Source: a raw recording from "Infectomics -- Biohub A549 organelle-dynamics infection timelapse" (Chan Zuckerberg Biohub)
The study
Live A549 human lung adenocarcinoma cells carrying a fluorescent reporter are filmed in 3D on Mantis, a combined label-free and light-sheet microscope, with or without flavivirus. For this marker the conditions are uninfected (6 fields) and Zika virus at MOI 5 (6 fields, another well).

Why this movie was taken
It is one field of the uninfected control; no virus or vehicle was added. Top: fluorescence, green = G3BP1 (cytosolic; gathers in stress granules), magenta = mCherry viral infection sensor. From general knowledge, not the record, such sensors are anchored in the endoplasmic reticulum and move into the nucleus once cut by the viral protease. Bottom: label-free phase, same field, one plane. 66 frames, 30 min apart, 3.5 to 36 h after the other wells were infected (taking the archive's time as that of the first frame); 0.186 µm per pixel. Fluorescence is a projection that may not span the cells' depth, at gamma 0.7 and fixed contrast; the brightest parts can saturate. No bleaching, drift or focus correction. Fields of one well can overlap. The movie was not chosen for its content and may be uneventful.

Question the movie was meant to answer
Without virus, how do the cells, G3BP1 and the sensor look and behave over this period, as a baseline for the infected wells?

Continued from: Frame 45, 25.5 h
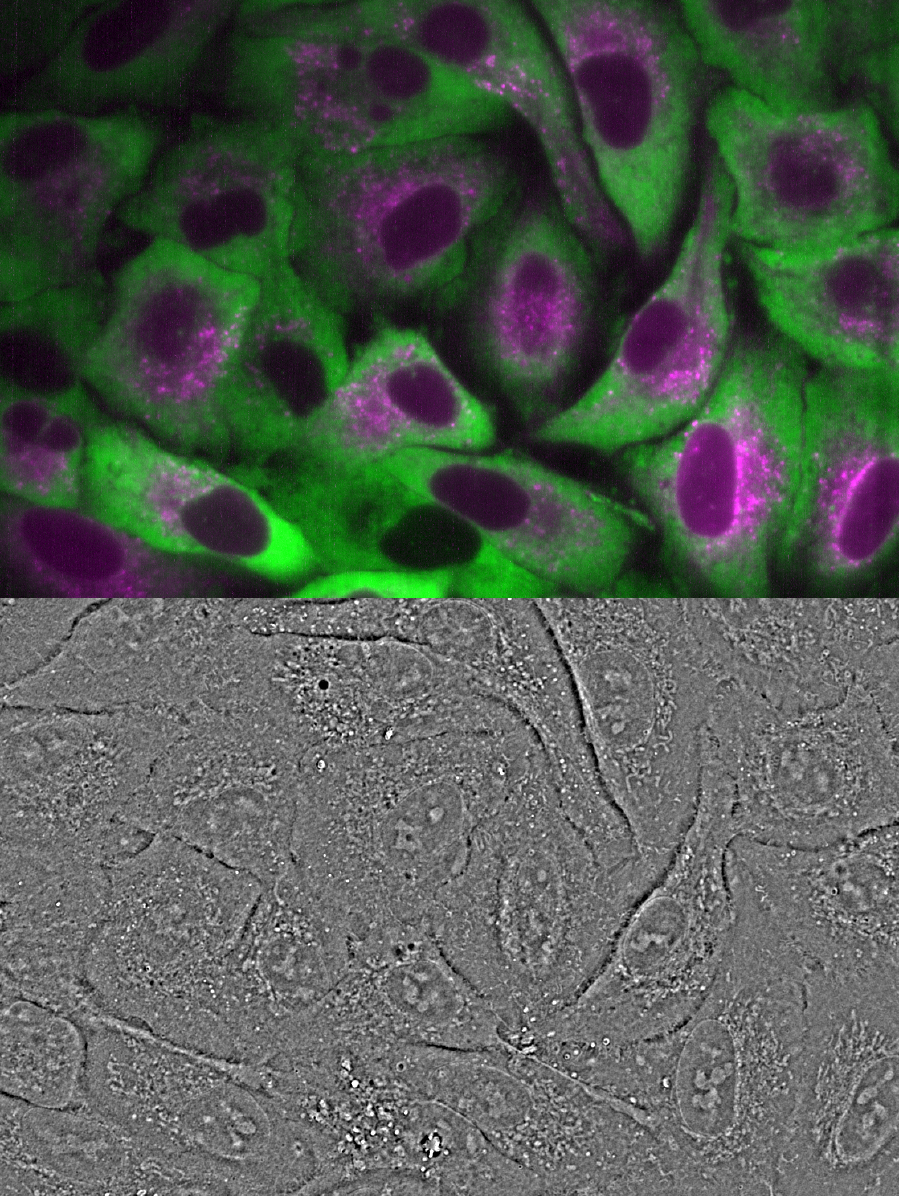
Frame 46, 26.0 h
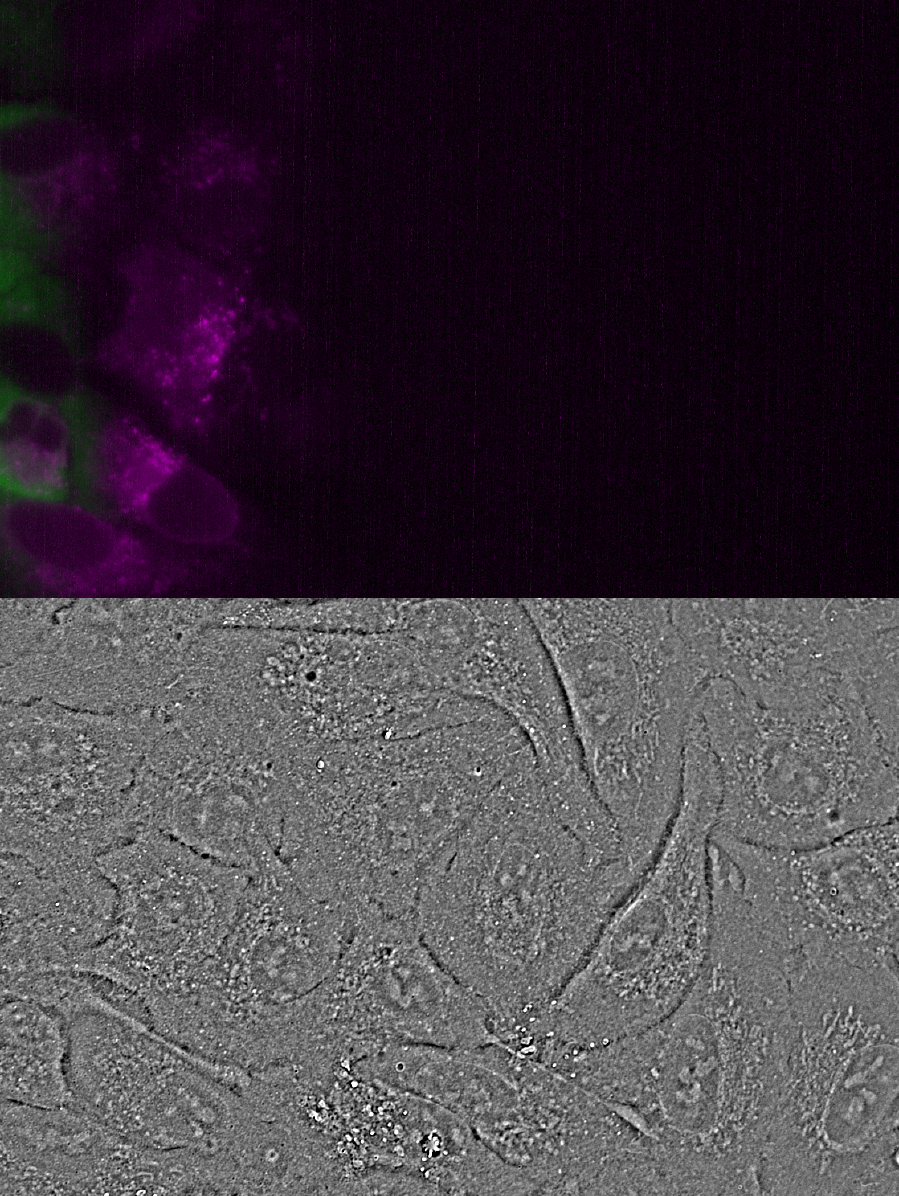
The cells remain a living, attached sheet, and the near-total loss of both reporters between 25.5 and 26.0 h is a fluorescence-imaging failure, not a biological response. Phase still shows flat cells with continuous borders, intact nuclei and nucleoli in the region that has gone dark. Synchronised death, lysis or reporter degradation within 30 min should have disrupted that morphology or left debris. G3BP1 also disappears closer to the field's edge than the sensor does, so cells in between appear to have lost G3BP1 alone. That pattern cuts across cells, as an illumination or imaged-depth fault would, and says nothing about expression.

In the surviving strip, G3BP1 is still diffuse and excluded from nuclei, and sensor puncta remain perinuclear. Stress granules and nuclear mCherry cannot be judged elsewhere.

By phase, no cell rounds for mitosis. The spindle-shaped cell keeps its tapered process and stays wedged between its neighbours, with only modest margin changes, so ordinary interphase remodelling probably continues.

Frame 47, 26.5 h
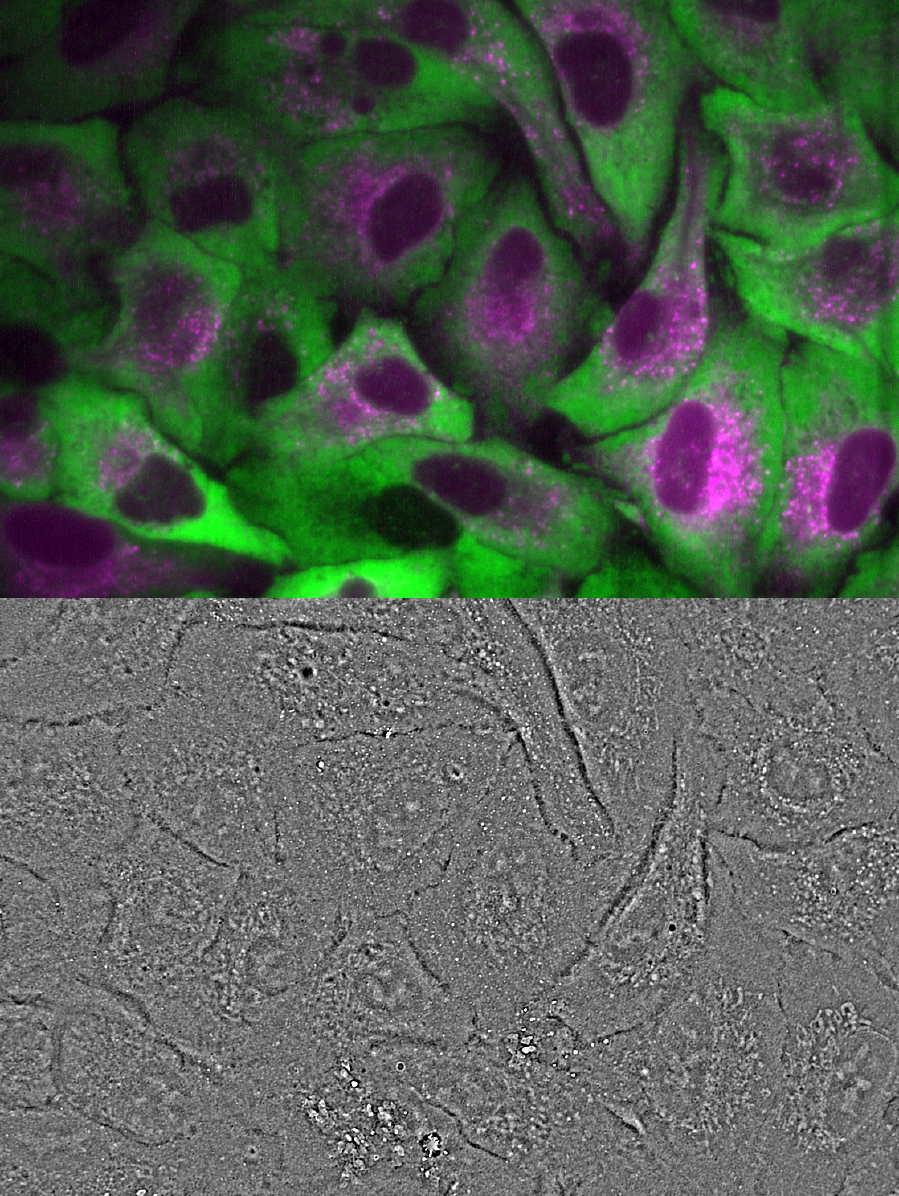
The cells come through the lost exposure unchanged: both reporters return across the field within 30 min, with the same differences in level between cells. G3BP1 and the sensor could hardly have been degraded and resynthesised to those levels in every cell so quickly, so this confirms that the 26.0 h loss was an imaging fault. Typical G3BP1 is even about 16% higher than just before the fault, partly undoing the earlier fade, which supports the view that the fade too was technical and that these levels do not report synthesis.

G3BP1 again fills the cytosol smoothly and stays out of nuclei, with no clear stress granules. The strongest sensor daughters keep dense juxtanuclear puncta and evenly hazy nuclei about 14 h after division, while the granule-rich cell's nucleus stays nearly free of mCherry, which further supports an expression-linked baseline.

The spindle-shaped cell keeps its puncta along the flank it shifted them to before the fault, so that polarity persists. Puncta still overlie the large central cell's lower nucleus. Near the upper edge, one cell has small round G3BP1-excluding bodies beside its nucleus, possibly micronuclei or vacuoles. No cell is in mitosis.

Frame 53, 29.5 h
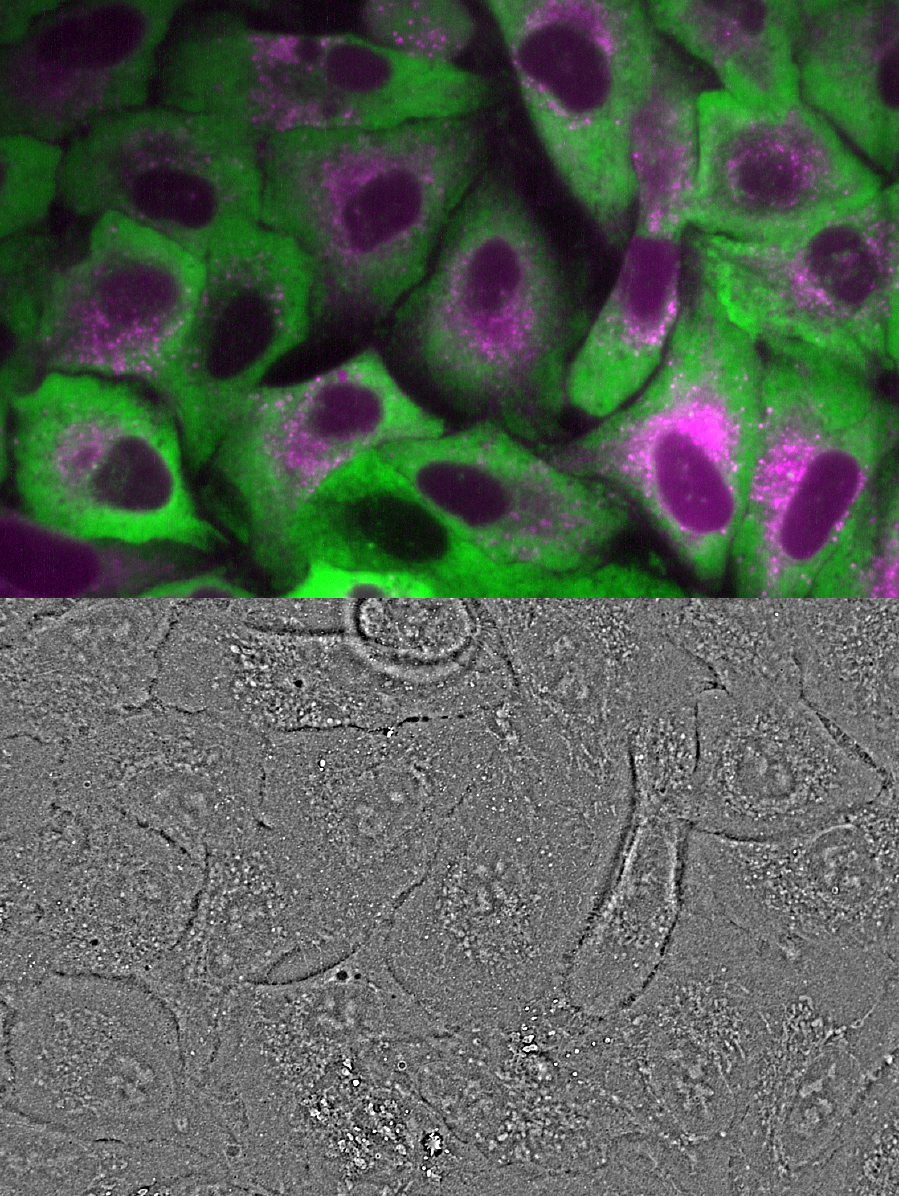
One cell at the upper edge gives up its long process and rounds, probably to divide. Its process thins from 27.0 h, is a strand by 29.0 h and has withdrawn by 29.5 h, leaving exposed substrate. The cell body is then a refractile ball with dim G3BP1, puncta and no clear nucleus, consistent with mitotic rounding. Detachment for another reason or early death remains possible until daughters appear.

Margins also shift elsewhere. A cell with strong G3BP1 replaces its tapered tail with a broad, rounded margin by 28.5 h, while mid-sheet neighbours part to open a wedge of substrate. The spindle-shaped cell detaches its lower end into a blunt lobe. Its nucleus moves up and stretches, and puncta now lie at both ends, so the flank polarity noted earlier was temporary.

In one strongest sensor daughter, puncta move from beside the nucleus to above it; both nuclei stay mCherry-hazy about 17 h after division. G3BP1 forms no clear stress granules.

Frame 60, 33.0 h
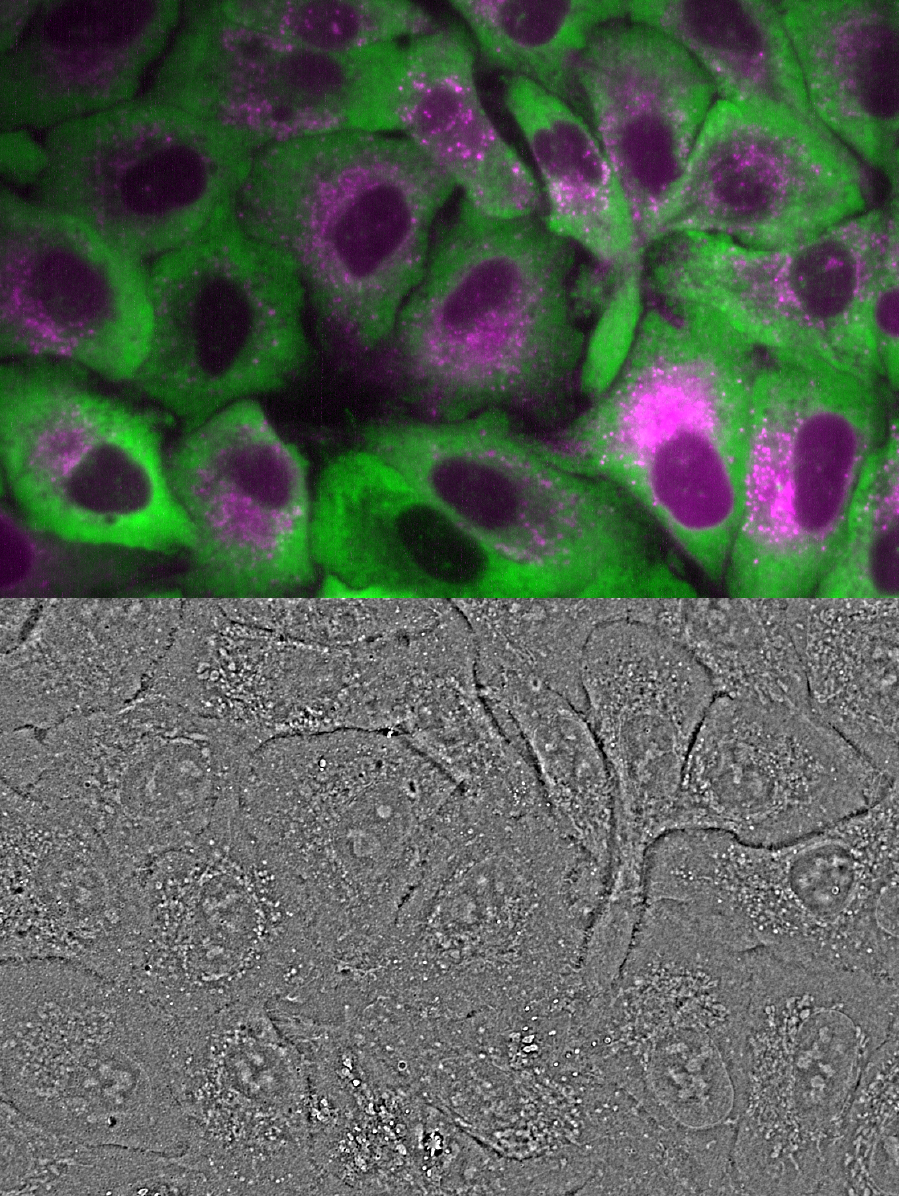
Two cells at the upper edge divide, so the uninfected culture still proliferates. The cell already rounded gives way by 30.0 h to small bodies, and by 33.0 h to two punctate cells with nuclei, probably its daughters; death no longer looks likely. Its large tapered neighbour is intact at 30.0 h, narrows and loses its clear nucleus by 30.5 h, and by 31.5 h two compact daughters occupy its place. The fully visible one has a lobed, G3BP1-excluding nucleus without strong mCherry gain.

The spindle-shaped cell then repolarises toward the cleared area: its nucleus moves steadily about 20 µm upward, its upper end fans out and its old lower lobe becomes a necked tail, as expected if it migrates into space freed by mitosis.

Lower down, a cell abruptly withdraws an arm between 32.0 and 32.5 h, consistent with adhesion release under actomyosin tension. In one strongest sensor daughter, a single G3BP1-bright spot sits within the sensor puncta from 30.5 h onward. Its place suggests the centrosomal region, though nothing marks it, and one stable spot is not the scattered pattern of stress granules. G3BP1 is otherwise smooth, and both strongest sensor daughters' nuclei remain hazy about 20 h after division.

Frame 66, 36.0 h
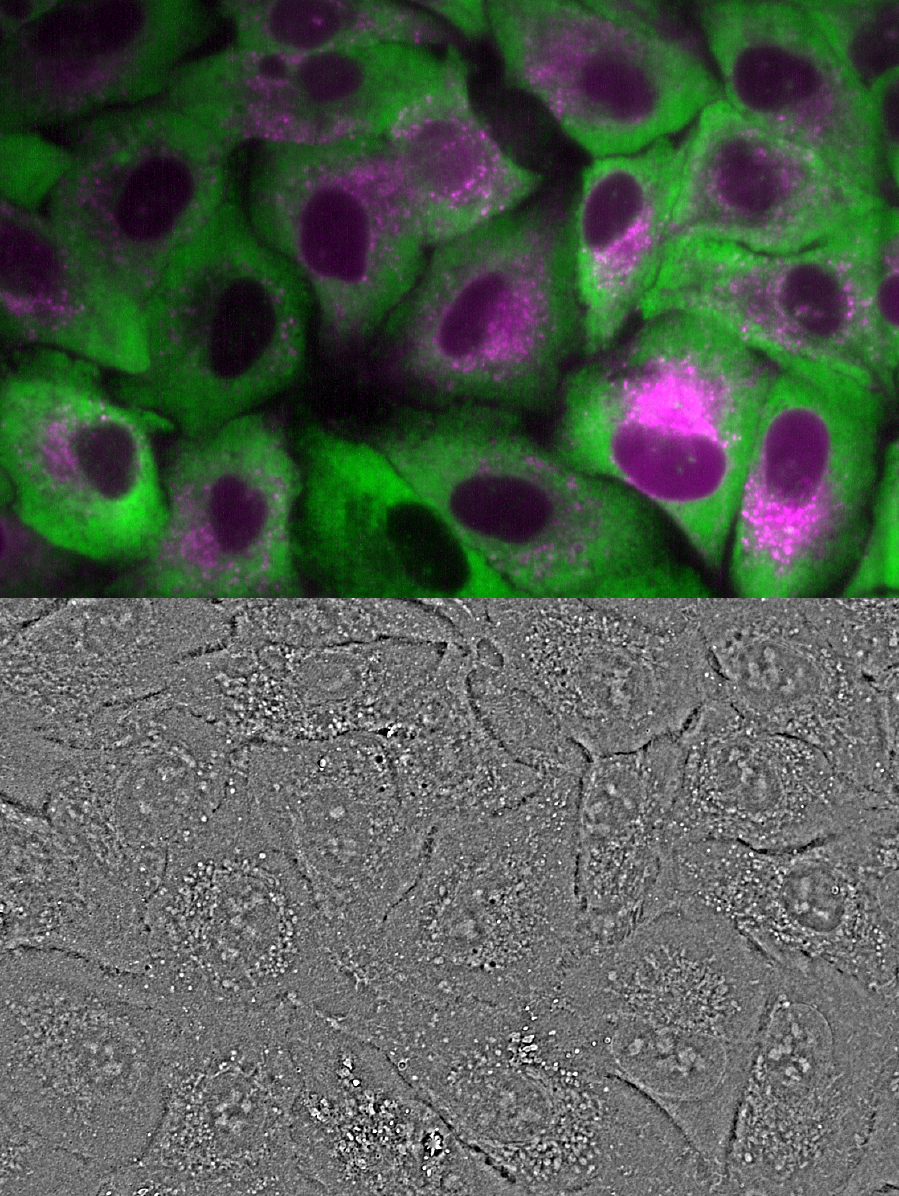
The spindle-shaped cell finishes its move into the space freed by mitosis. Its nucleus travels on and its front broadens, while the necked tail shrinks steadily and is gone by 35.5 h, consistent with rear adhesions releasing and actomyosin pulling the rear in. The smaller cell beside it shifts into the vacated area, opening a gap behind.

In one strongest sensor daughter, the nucleus turns abruptly between 33.0 and 33.5 h, then stays put, flattened or notched against its puncta. The sister's puncta move from beside to below its nucleus by 36.0 h and carry the lone G3BP1 spot with them, so the spot belongs to that juxtanuclear organisation, which changes without division. Neither has divided again about 23.5 h after birth, and both nuclei remain hazy, so baseline nuclear mCherry can persist throughout interphase.

At the field's upper corner, a cell rounds at 34.5 h with puncta beside a dark band, probably chromosomes, and by 35.0 h two cells with nuclei lie in its place, so it has very probably divided.

As a baseline, uninfected cells divide, migrate and keep G3BP1 diffuse without clear stress granules. Recorded mCherry drops slightly everywhere at 33.5 h, so infected nuclei are better compared with their own perinuclear signal than by raw brightness.

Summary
The uninfected A549 cells act as a proliferating, motile epithelial sheet that fills open substrate between 3.5 and 36 h. About eleven cells divide with both daughters at least partly in view, between 4.0 and 22.0 h and again from about 29.5 to 35.0 h, and four more edge cells probably divide (7.5, 14.5, 21.0 and 22.0 h). In those seen clearly, the cell rounds, admits G3BP1 to the former nuclear area, splits within about an hour, then respreads as G3BP1-excluding nuclei re-form. Neighbours use the freed space; the spindle-shaped cell moves into one such gap from about 31 to 36 h, and its tail is gone by 35.5 h.

G3BP1 stays diffuse in the cytosol, consistent with translation continuing without strong stress. The sensor stays mainly in perinuclear puncta, possibly lysosomes or autophagic bodies, which move with polarity and nuclear shape. The strongest sensor cell has a mCherry-hazy nucleus from 3.5 h, divides at 12.5 h, and its daughters keep a similar haze to 36 h. The fluorescence loss at 26.0 h is technical: phase shows intact cells, and both reporters return by 26.5 h.

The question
The movie answers clearly for this field: without virus, cells survive, divide and migrate, and G3BP1 forms no obvious stress granules (3.5, 11.0, 20.0, 25.5 and 36.0 h). Spots inside cells never exceed about seven per frame here, while the same count reaches about 20 in a Zika-well field after 22 h, so granules of that kind would have shown. It answers only partly for the sensor. Most nuclei stay dim, but mCherry varies between cells and is highest in the strongest sensor lineage (3.5–36.0 h), so brightness alone cannot prove infection. Nuclear signal scaled to perinuclear signal is safer: it was about 0.2–0.5 in eight nuclei here at 33.0 h, but above 1 in some late Zika-well nuclei. Mitotic mixing (5.0, 12.0 and 21.0 h) and overlying puncta (25.0 h) can also confuse the readout.

One field cannot give the frequency of these events. Projection depth and saturation could hide small granules. Fluorescence at 26.0 h should be excluded. Recorded mCherry steps down at 9.5 and 33.5 h and up at 18.5 h in both wells, and both reporters fade together from 20 to 25.5 h, so slow or stepwise changes need correcting before they are read as biology.

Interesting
1. The strongest sensor cell and both daughters carry nuclear mCherry for the whole 32.5 h. The mother's nucleus was already as bright before mitosis, which argues against mitotic trapping, and across the eight nuclei at 33.0 h nuclear rises with perinuclear signal. This fits high expression with a small untethered fraction; virus-independent cleavage remains possible. I am confident of the persistence, not the cause. A related ER-anchored sensor showed no nuclear increase in uninfected U2OS cells (PMC9640912). Test a cleavage-dead sensor, blot for fragments and plot nuclear against total mCherry.

2. Nuclei often re-form lobed or C-shaped around puncta, then smooth over hours (12.5–25.5 h). In one strongest sensor daughter a lone G3BP1 spot stays within the puncta and moves with them (30.5–36.0 h), hinting that this is the centrosomal region. In HeLa cells, excess NuMA at spindle poles bends chromosomes and new nuclei around the poles (PMC12669695), so poles may mould nuclei here too. The sequence is well supported, the cause is a guess, and notching also occurs without division. Label centrosomes, lamin and DNA, and perturb dynein or microtubules.

3. One upper-edge cell, the same throughout and not seen to divide, has small round G3BP1-excluding bodies beside its nucleus at 3.5, 11.0, 20.0, 25.5 and 36.0 h. At 16.0 h they exclude G3BP1 as fully as the nucleus and hold nearly as much mCherry, and they outlast the transient vacuoles, so micronuclei are plausible; confidence is moderate. Elsewhere, ruptured micronuclei can activate cGAS, which could affect an antiviral baseline. Test with DNA, lamin and cGAS markers.

